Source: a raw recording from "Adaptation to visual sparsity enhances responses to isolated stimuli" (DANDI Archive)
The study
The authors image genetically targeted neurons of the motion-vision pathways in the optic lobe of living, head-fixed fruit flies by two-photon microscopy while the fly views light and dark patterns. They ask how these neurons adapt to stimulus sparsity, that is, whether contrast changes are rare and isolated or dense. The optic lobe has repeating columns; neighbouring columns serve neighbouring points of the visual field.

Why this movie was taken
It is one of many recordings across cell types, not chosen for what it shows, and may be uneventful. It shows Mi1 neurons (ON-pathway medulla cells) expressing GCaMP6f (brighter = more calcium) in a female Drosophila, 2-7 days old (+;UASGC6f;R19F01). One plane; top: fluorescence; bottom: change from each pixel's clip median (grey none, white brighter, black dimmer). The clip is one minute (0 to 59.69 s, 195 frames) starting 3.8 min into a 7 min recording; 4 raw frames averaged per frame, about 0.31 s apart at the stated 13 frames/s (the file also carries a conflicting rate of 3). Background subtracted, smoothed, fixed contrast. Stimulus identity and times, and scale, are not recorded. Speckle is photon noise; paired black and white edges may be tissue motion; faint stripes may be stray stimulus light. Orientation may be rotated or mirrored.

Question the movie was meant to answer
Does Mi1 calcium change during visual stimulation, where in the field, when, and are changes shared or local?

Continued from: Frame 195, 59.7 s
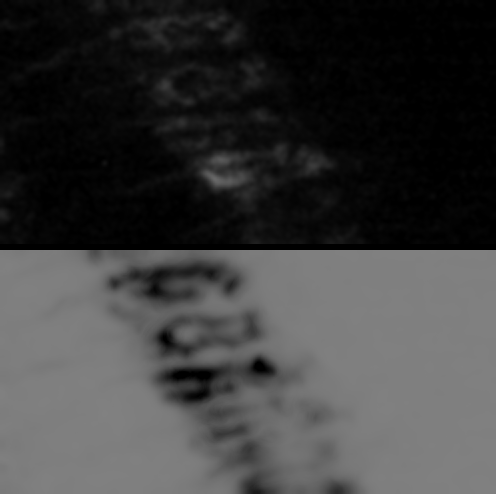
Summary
Mi1 cells relay light increases column by column. From other work, light reduces glutamate release from L1 and Mi1 calcium rises, through glutamate- and GABA-dependent inhibition spread over several routes (PMC6845231); Mi1 then excites T4. GCaMP6f here reports calcium in a row of looped arbors, probably one per column.

Most columns held steady, lost calcium together near 4.6 s and regained it at different times by about 7 s. From about 8 to 36 s the columns fluctuated quickly and partly independently. The first loop and fourth arbor alternated around 10 to 12 s, several columns rose together at 13.2 s, the first two loops were low at 19.7 s and back by 20.3 s, and the second loop dipped to half its median at 31.7 s. From 36 s most of the row lost calcium, the first loop later, and fluctuation subsided. After brief recoveries the first three columns stayed low while the fourth stayed bright and steady; it eased down and then fell steeply after 56 s. All columns ended below their medians. Changing, then steadier local light would explain much of this, but adaptation or another loss of signal could explain the slow final decline.

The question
The movie answers this partly. Mi1 signal clearly changes, in the arbors and sometimes their neurites, and changes are both shared and local. Shared changes include the drop at 4.6 s, the loss after 36 s and the low state at 59.7 s. Between 8 and 36 s the first three columns mostly varied together, the arbors beyond the fourth varied as a separate group, and the fourth followed either only weakly. Overall the columns' fast changes correlated at only about 0.3, against about 0.8 in two other Mi1 recordings, one of which showed brief transients in all columns about every 6 s. So this minute is unusually local and has no such regular shared transient. Tracked sideways movement accounted for about 10 to 30% of the arbors' fast variation, but about half in the neurite beside the first loop, so arbors are the safer evidence. Without stimulus times, no change can be tied to a stimulus, nor sparse input distinguished from dense.

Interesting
First, neighbouring columns held opposite states for seconds, notably from 45 to 53 s. This could reflect lasting local contrast, lateral inhibition or different adaptation. I am fairly sure of the difference in signal, unsure of its cause. Mapping each receptive field, then lighting single columns with and without neighbours, would separate these.

Second, the first loop's neurite-side end varied with two neurites (correlations about 0.6 and 0.9) more than with the loop itself (about 0.3), staying bright at 18.8 s and falling later from 42.5 s. It may be another Mi1 cell or a distinct compartment of the same cell. Confidence is moderate, because this end and those neurites also follow tissue position. Sparse labelling with volumetric imaging would show which.

Third, the row passed from rapid fluctuation to slow change after about 36 to 40 s, and later declines in the first loop and fourth arbor, over about 3 to 5 s, outlasted GCaMP6f decay. The stimulus may have changed from dynamic to static, followed by slow adaptation or withdrawal of drive. Outlines stayed sharp and in place, and signal had risen over the first half minute, so defocus and bleaching are poor explanations, though not excluded. Repeating known stimuli with a calcium-insensitive red fluorophore would test this.

